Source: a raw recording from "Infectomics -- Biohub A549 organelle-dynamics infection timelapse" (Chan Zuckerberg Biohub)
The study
An organelle-dynamics collection in which live A549 human lung adenocarcinoma cells carrying a fluorescent reporter are imaged in 3D over time by light-sheet and label-free microscopy, with or without flavivirus. With this marker, 30 fields were filmed with Zika virus (MOI 5) and 6 uninfected (well D6).

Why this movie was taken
It is one Zika field of many, not chosen for what it shows. Left: fluorescence, green = G3BP1 (cytosolic; gathers in stress granules), magenta = pAL17, a viral infection reporter. The record does not explain how pAL17 works; from general knowledge, such sensors are anchored in the endoplasmic reticulum and move into the nucleus once the viral protease cuts them. Right: label-free phase of the same field, one plane. 55 frames, 30 min apart, 3 to 30 h after infection (taking the archive's 'hours post perturbation' as the first frame); 0.227 µm per pixel. Fluorescence is a projection that may not span the cells' whole depth, with fixed contrast and gamma 0.7; the brightest parts can saturate. Bleaching, drift and focus are uncorrected. Fields of one well can overlap.
Question the movie can be used to ask: in cells given Zika virus, do the distributions of G3BP1 and the infection reporter, and the cells' appearance, change over time, and how does this vary between cells?

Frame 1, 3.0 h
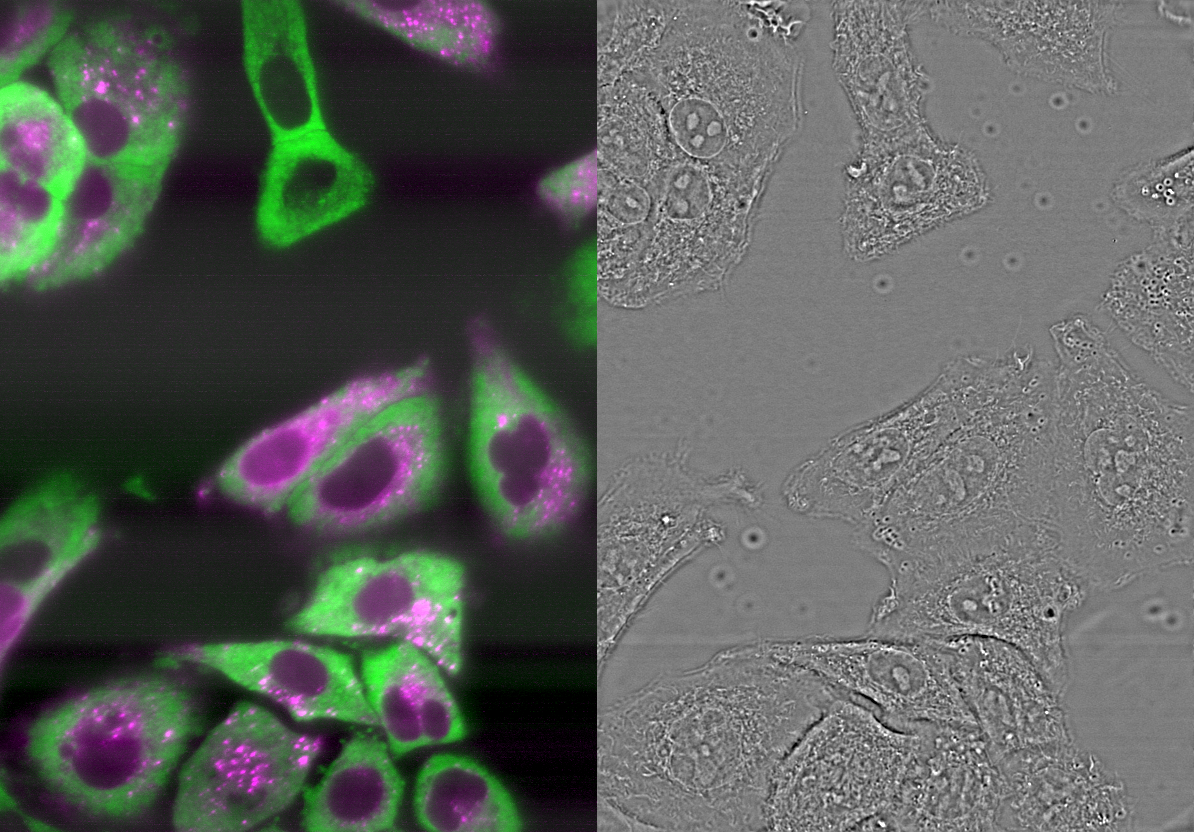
These A549 lung epithelial cells are at the start of a contest between Zika virus and the host's translational stress response. From other work, flaviviruses translate and replicate their RNA on ER membranes, where the viral protease NS2B-NS3 cuts the polyprotein. Double-stranded RNA can activate PKR, which phosphorylates eIF2α and stalls translation; G3BP1 then condenses with the released mRNA into stress granules, though Zika often suppresses this. The movie probes whether and when each cell shows G3BP1 condensation, reporter relocation or damage.

At 3 h, G3BP1 still fills the cytoplasm smoothly and is largely excluded from nuclei, with no clear stress granules, so there is no visible sign of a strong translational arrest. pAL17 lies mostly in perinuclear puncta and diffuse cytoplasmic signal, and most nuclei are dim. The puncta could be reporter in ER-derived, Golgi or lysosomal compartments. One cell of the central pair already has a brighter nucleus; this early, baseline leakage or overlying ER is as plausible as cleavage. Two joined cells above show almost no pAL17, probably lacking expression, so they may not report infection at all. Phase shows spread, attached cells with distinct nucleoli; some carry vacuole- or droplet-like bodies, and one nucleus is lobed, before any obvious cytopathic effect.

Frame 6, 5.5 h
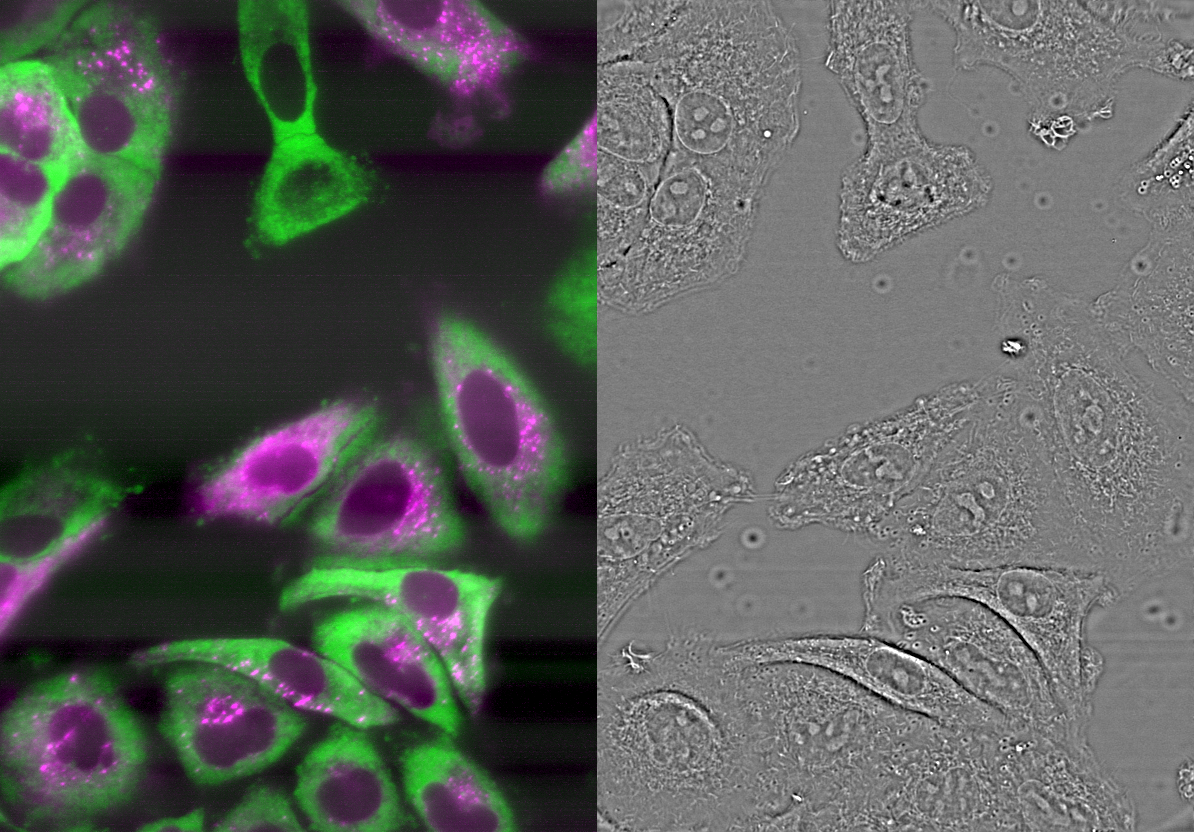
At 5.5 h the cells still behave mostly like a growing, moving culture. The lower cell with scattered pAL17 puncta and no clear nucleus at 3 h was probably in mitosis: by 3.5 h two smaller cells replace it. The daughters flatten, and the one that can be followed best shows a nucleus with its puncta gathered beside it, as expected for Golgi or other endomembranes reassembling after division.

G3BP1 stays diffuse, so no cell shows a visible stress-granule response. The tiny G3BP1 specks lie at cell margins, where phase shows ruffles and retracting edges, so they are probably cytoplasm in protrusions.

The central cell with early nuclear pAL17 signal shortens, and its nucleus dims relative to the cytoplasm around 4–4.5 h before both brighten. Cleavage could contribute, but thickening with overlying ER fits equally well. Its right-hand neighbour's lobed nucleus became a smooth oval, so that shape was reversible and not an early sign of damage.

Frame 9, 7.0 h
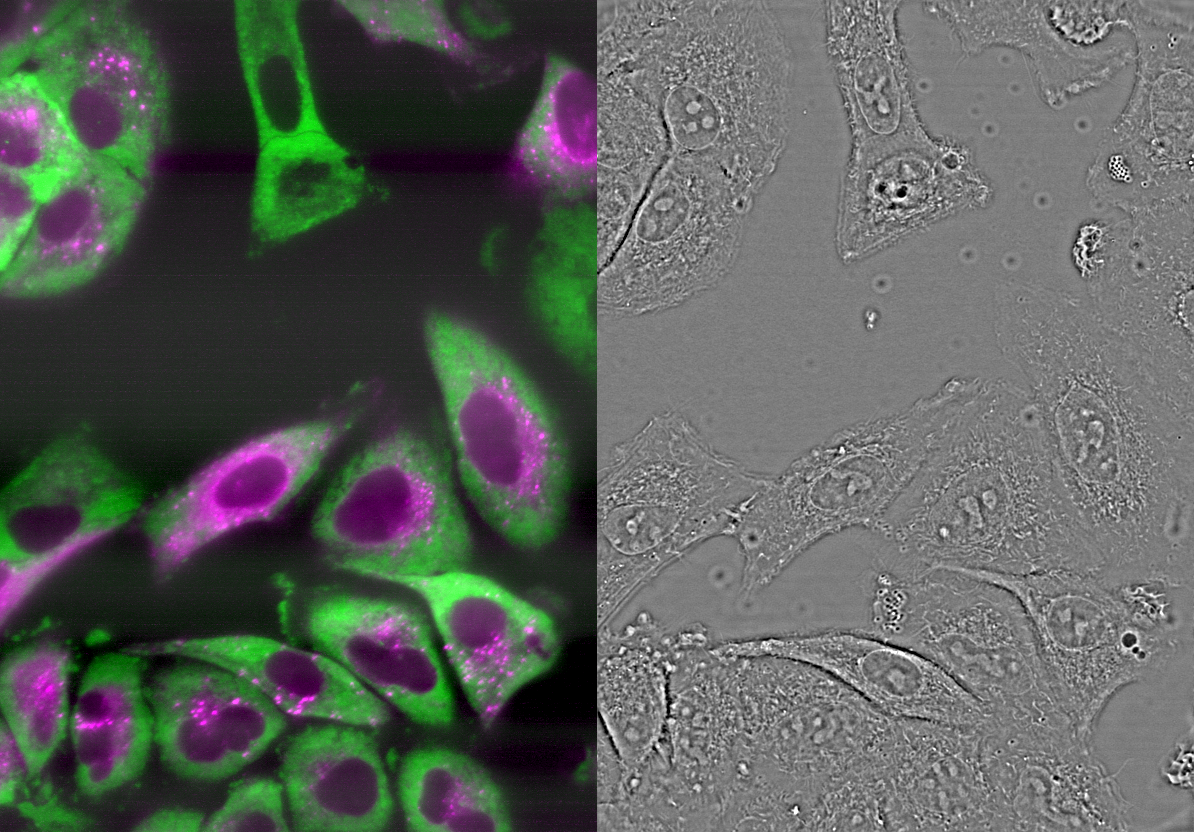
The culture is still dividing, with no visible stress-granule response: G3BP1 remains diffuse in interphase cells. The lower-left cell goes through mitosis. At 6 h it is rounded, and its clear nuclear outline is gone, consistent with nuclear envelope breakdown. By 6.5 h two strongly blebbing daughters have separated, and by 7 h they have spread again with G3BP1-poor nuclei. That blebbing is transient, so it reflects cortical contractility and re-spreading after division rather than virus-induced death.

The central pAL17-bright cell compacts until 6 h, then extends toward its left neighbour and elongates. As it spreads, its nucleus becomes darker than the surrounding pAL17-rich cytoplasm. This weakens cleavage as the cause of its earlier nuclear brightness and favours overlying ER in a thicker cell.

The cell to the lower right gains dark, round bodies at its margin that exclude G3BP1, probably vacuoles or engulfed debris; they are not evidence of infection by themselves.

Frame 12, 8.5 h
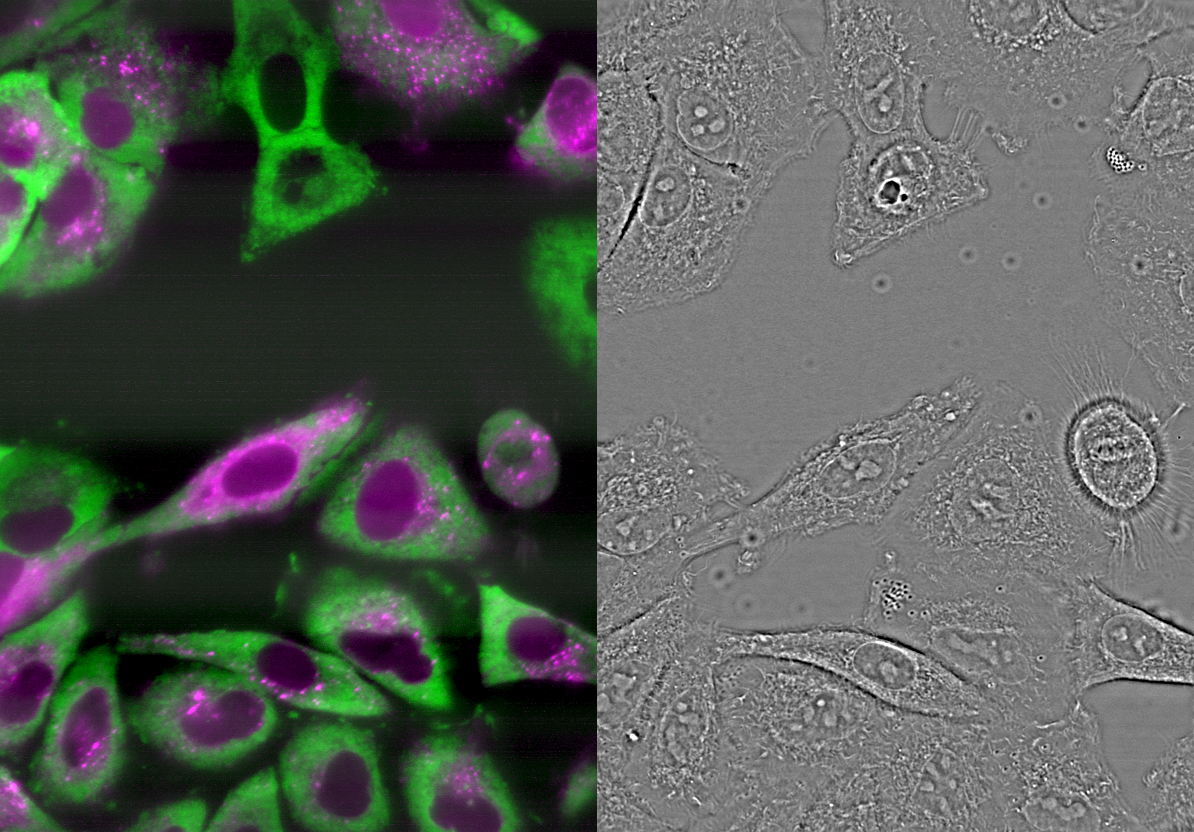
The first infection signal appears while the culture is still cycling and moving. In the large upper-left cell, nuclear pAL17 rises from about equal to the cytoplasm at 7 h to 1.8 times it by 8.5 h; in the right-hand neighbour of the central bright cell it goes from 0.9 to 1.4 times. In uninfected fields of the same experiment most nuclei stay dimmer than the cytoplasm throughout, so the likely cause is viral protease releasing the reporter from membranes, although the record does not document the sensor.

The large cell right of the central pair shows a smaller nuclear rise by 7.5 h, then enters mitosis: by 8 h its nucleoli are indistinct, and by 8.5 h it is rounded, tethered by radiating retraction fibres, with a band-like mass that is probably condensed chromosomes. G3BP1 now reaches the former nuclear region, as expected once the envelope opens, while pAL17 puncta scatter around it. Reporter mixing at this stage cannot be read as cleavage.

Its neighbour below pulls in its long process and moves away, and its dark bodies are gone by 7.5 h. In the pAL17-poor pair, the lower cell's dark bodies give way to one larger body, perhaps by vacuole fusion. Interphase cells still show diffuse G3BP1 without clear stress granules, and the central bright cell keeps pAL17 mainly outside its nucleus.

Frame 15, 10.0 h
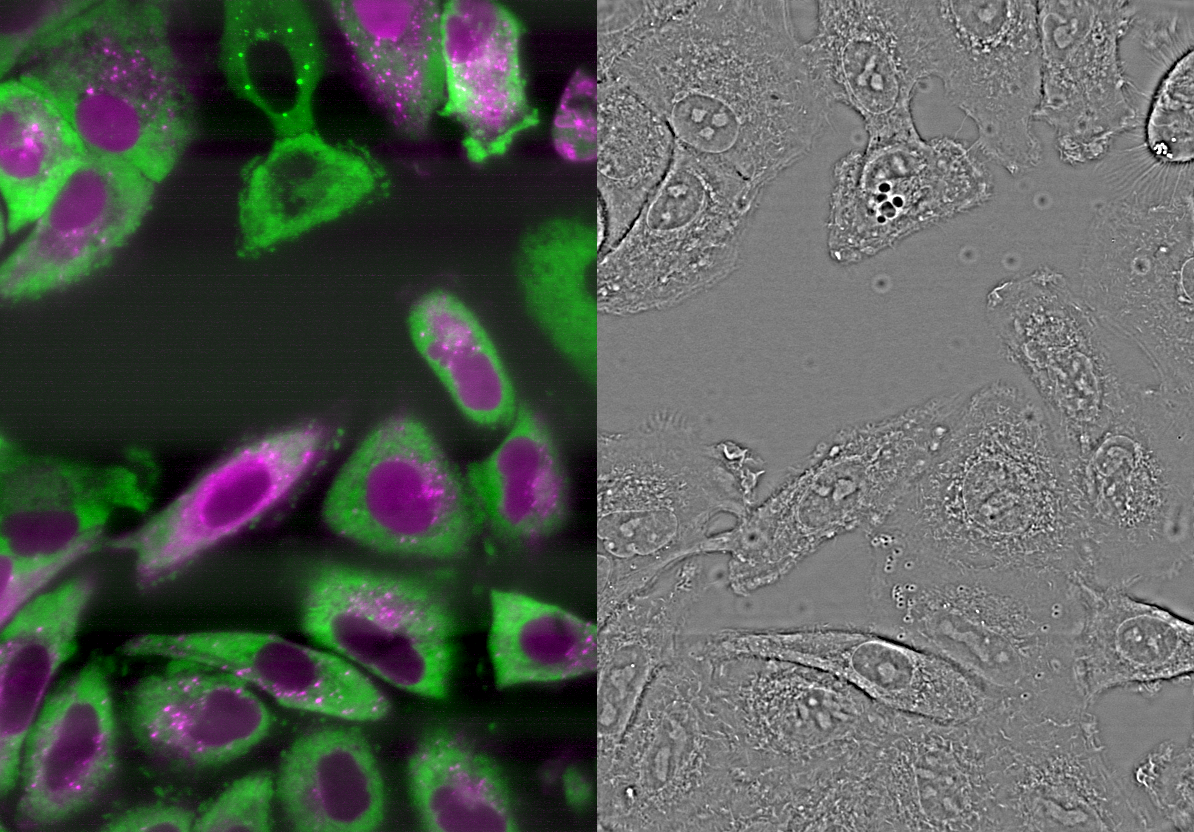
Infected cells now begin to separate by reporter state, and one cell mounts the first clear stress-granule response. pAL17 keeps accumulating in nuclei: by 10 h it is about 2.5 times the cytoplasm in the large upper-left cell and 2.1 times in the right-hand neighbour of the central bright cell, consistent with growing viral protease activity. The central bright cell's own nucleus stays near 0.6.

The rounded mitotic cell divides by 9 h. Its daughters spread with lobed nuclei, already holding two to three times the cytoplasmic reporter by 10 h; in uninfected fields, new daughters keep dim nuclei, so division alone is a poor explanation. Another cell, at the upper right, has rounded by 10 h with retraction fibres and mixed reporter signal, consistent with mitosis.

The upper cell of the pAL17-poor pair has smooth G3BP1 through 9 h, then compact cytoplasmic foci around its nucleus at 9.5 h that persist at 10 h, while its diffuse G3BP1 dims. PKR sensing of viral RNA could drive this. In other work on A549 cells, Zika induces PKR-dependent eIF2α phosphorylation mostly after 12 h, without a detectable translation arrest [PMC10653888], so foci do not prove that translation has stopped. With so little pAL17 this cell cannot report whether it is infected. Its partner shows no foci, so the response is cell-specific.

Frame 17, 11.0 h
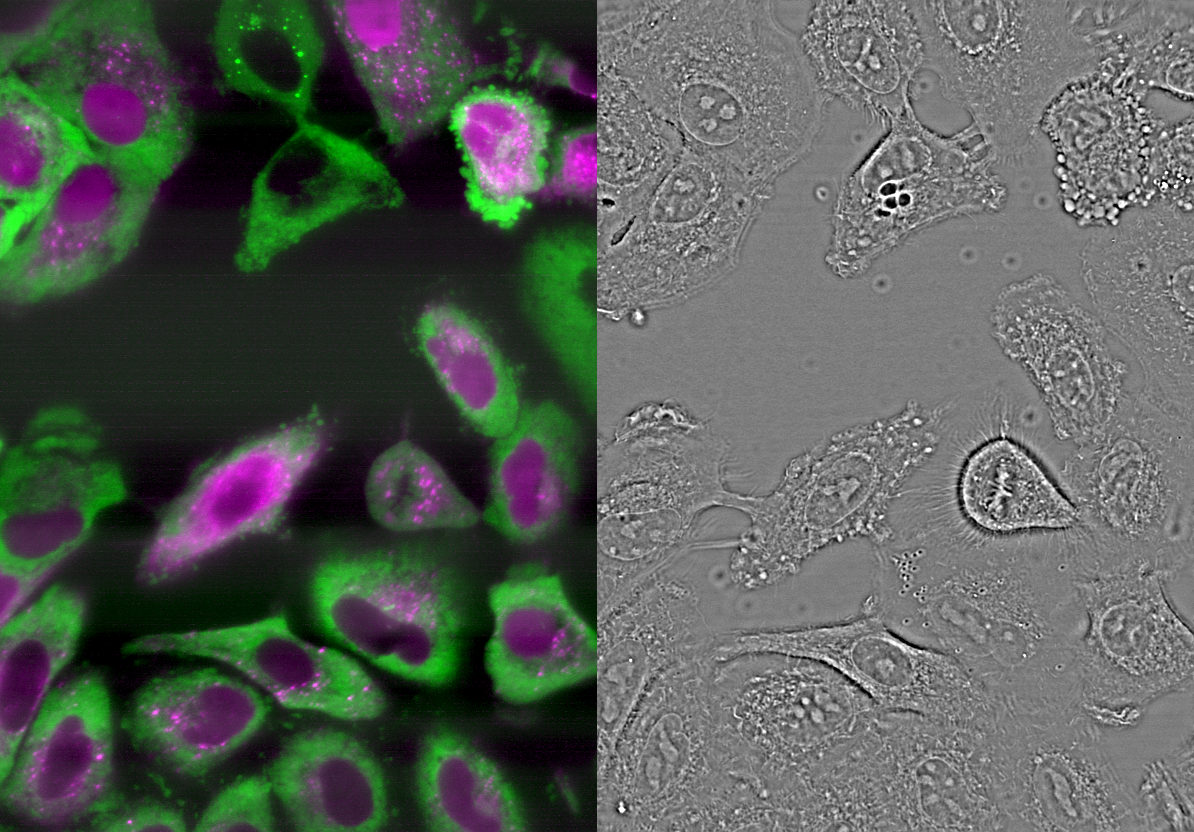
PAL17 moves further into infected nuclei while other cells divide. In the large upper-left cell, nuclear reporter reaches about four times the cytoplasm by 11 h, and the left-hand cell below it rises from 1.7 to about 2.5 times, both with smooth G3BP1. Reporter relocation therefore precedes any visible stress granules in them, as expected if protease acts before the stress response is triggered.

The right-hand neighbour of the central bright cell, whose nucleus had already filled, enters mitosis. By 10.5 h its nuclear outline is gone and pAL17 no longer fills a defined nucleus, so the envelope has probably opened. By 11 h it is rounded and fringed by retraction fibres, with a band-like metaphase plate flanked by reporter puncta. Its G3BP1 dims without forming foci, probably through mixing into the nuclear space and rounding partly beyond the imaged depth.

The mitotic cell at the upper right has apparently divided, leaving small, blebbing cells. The pAL17-bright cell beside it also contracts and blebs heavily by 10.5 h, yet keeps a lobed, G3BP1-poor nucleus; contractile detachment or early injury could explain it, and recovery would argue against death. The responding cell's stress granules persist and its partner still forms none. The central bright cell shortens, giving no clear cleavage signal.

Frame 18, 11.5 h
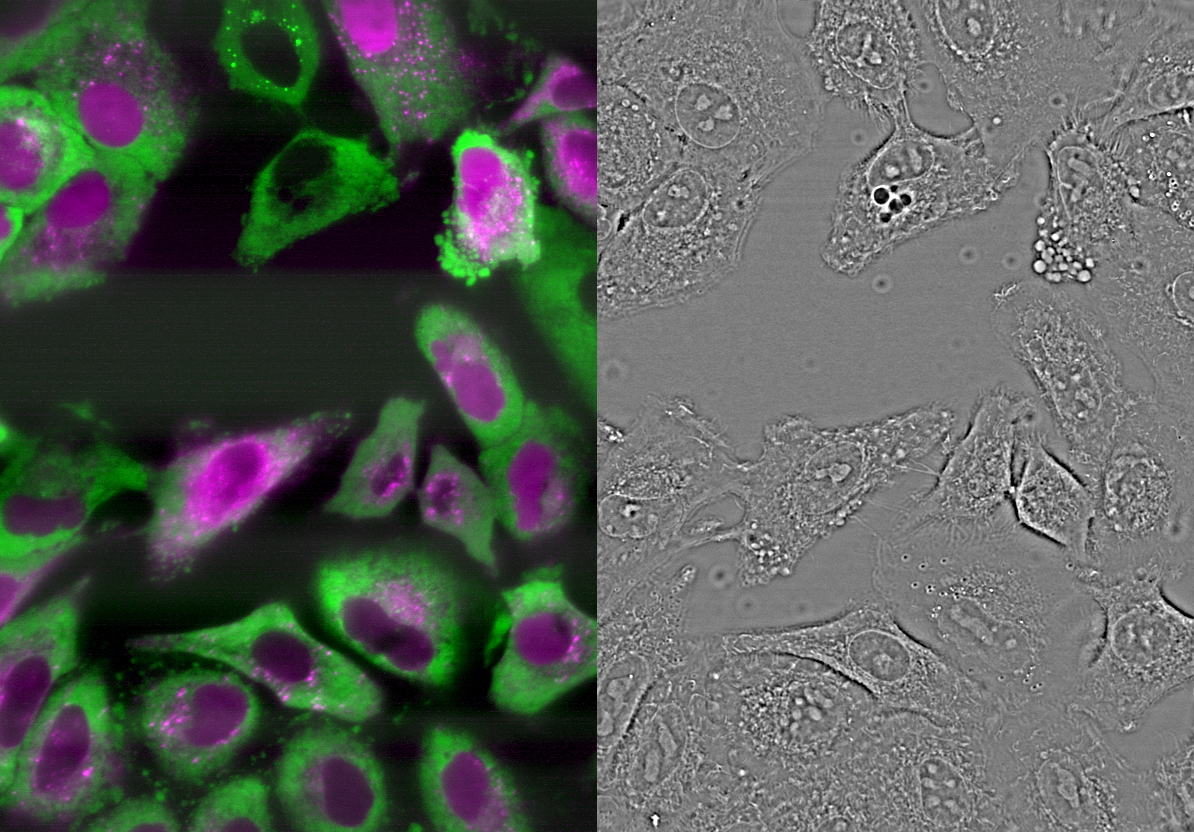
The right-hand neighbour of the central bright cell completes division within this half hour. Two angular daughters still touch at a narrow point, probably the midbody, and are already spreading. Each has a small, G3BP1-poor nucleus ringed by pAL17 puncta, so the nuclear barrier is probably re-forming while endomembranes regroup around it. Neither daughter shows G3BP1 foci.

The blebbing cell at the upper right partly recovers. Its blebs, which fringed most of its edge, now cluster mainly at one end as larger blisters, while the rest of the body smooths and elongates. That suggests contractility has become polarised as the cell re-spreads, and argues against progressive death so far. Its nucleus looks strongly pAL17-positive, but this compact cell is probably thick and its cytoplasm is bright too, so cleavage remains unproven.

The upper cell keeps its stress granules and its partner still forms none; in the partner, G3BP1-free holes match the dark vacuole-like bodies in phase. The central bright cell's nucleus remains darker than the surrounding reporter.

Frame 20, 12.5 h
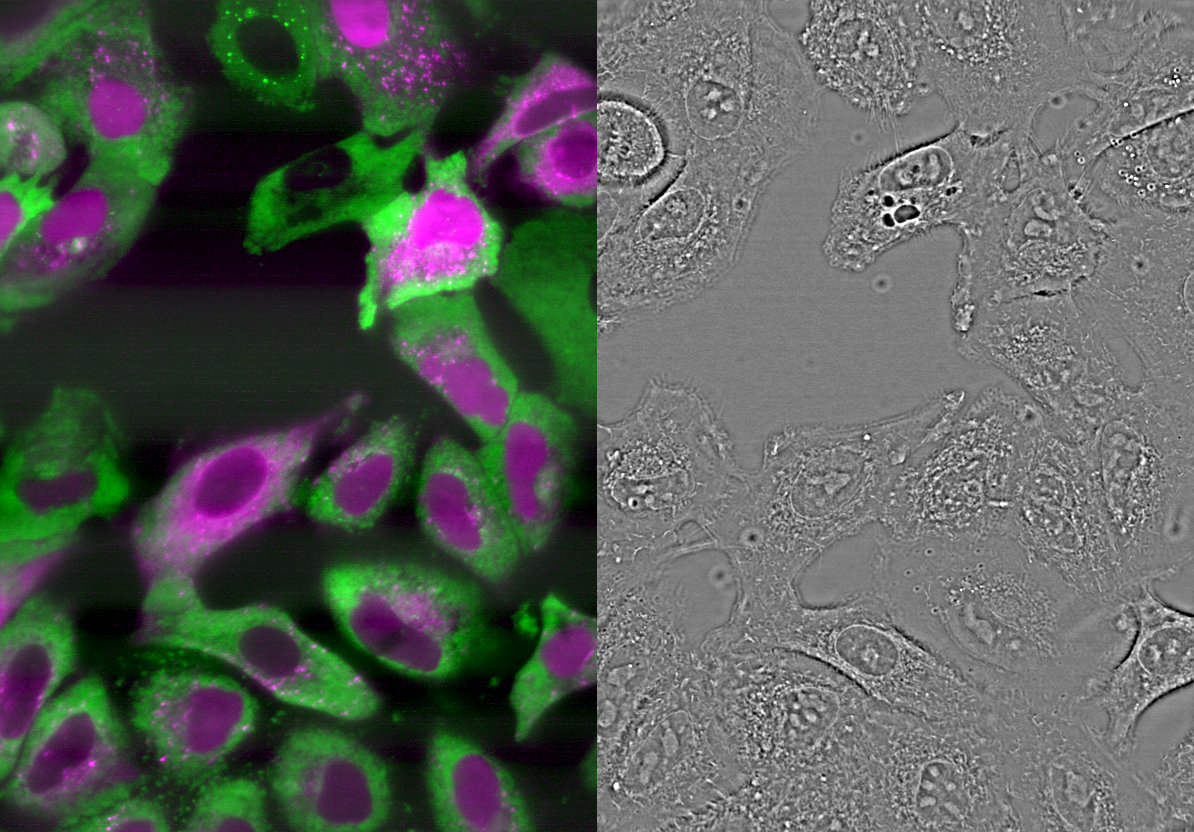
A reporter-expressing cell now makes stress granules: the left-hand cell of the upper-left group, smooth at 11.5 h, has scattered G3BP1 foci at 12 h. By 12.5 h most scattered foci have faded and a perinuclear G3BP1 cluster is visible, so the response fluctuates. Its nuclear pAL17 had been climbing since before 10 h, so probable viral protease activity came first and granules about two hours later.

The blebbing cell at the upper right recovers fully: it is smooth by 12 h and by 12.5 h has spread into an angular cell touching its neighbours, so its blebbing was a reversible burst of contractility. While its cytoplasmic pAL17 stays about level, its nuclear signal rises by more than half between 11.5 and 12.5 h, which thickness alone would not produce; release by viral protease fits. The central bright cell shows the opposite pattern, a dark nucleus with a bright rim, as expected for uncleaved reporter in ER and nuclear envelope.

Within an hour of division the new daughters' nuclei hold more pAL17 than their cytoplasm. Their parent's nucleus had reached twice its cytoplasm before mitosis, and uninfected daughters keep dim nuclei, so they probably re-import reporter already cleaved. A small upper-left cell loses its nuclear outline by 12 h and rounds by 12.5 h, consistent with mitosis. The pAL17-poor responder retains its granules; its partner still lacks them.

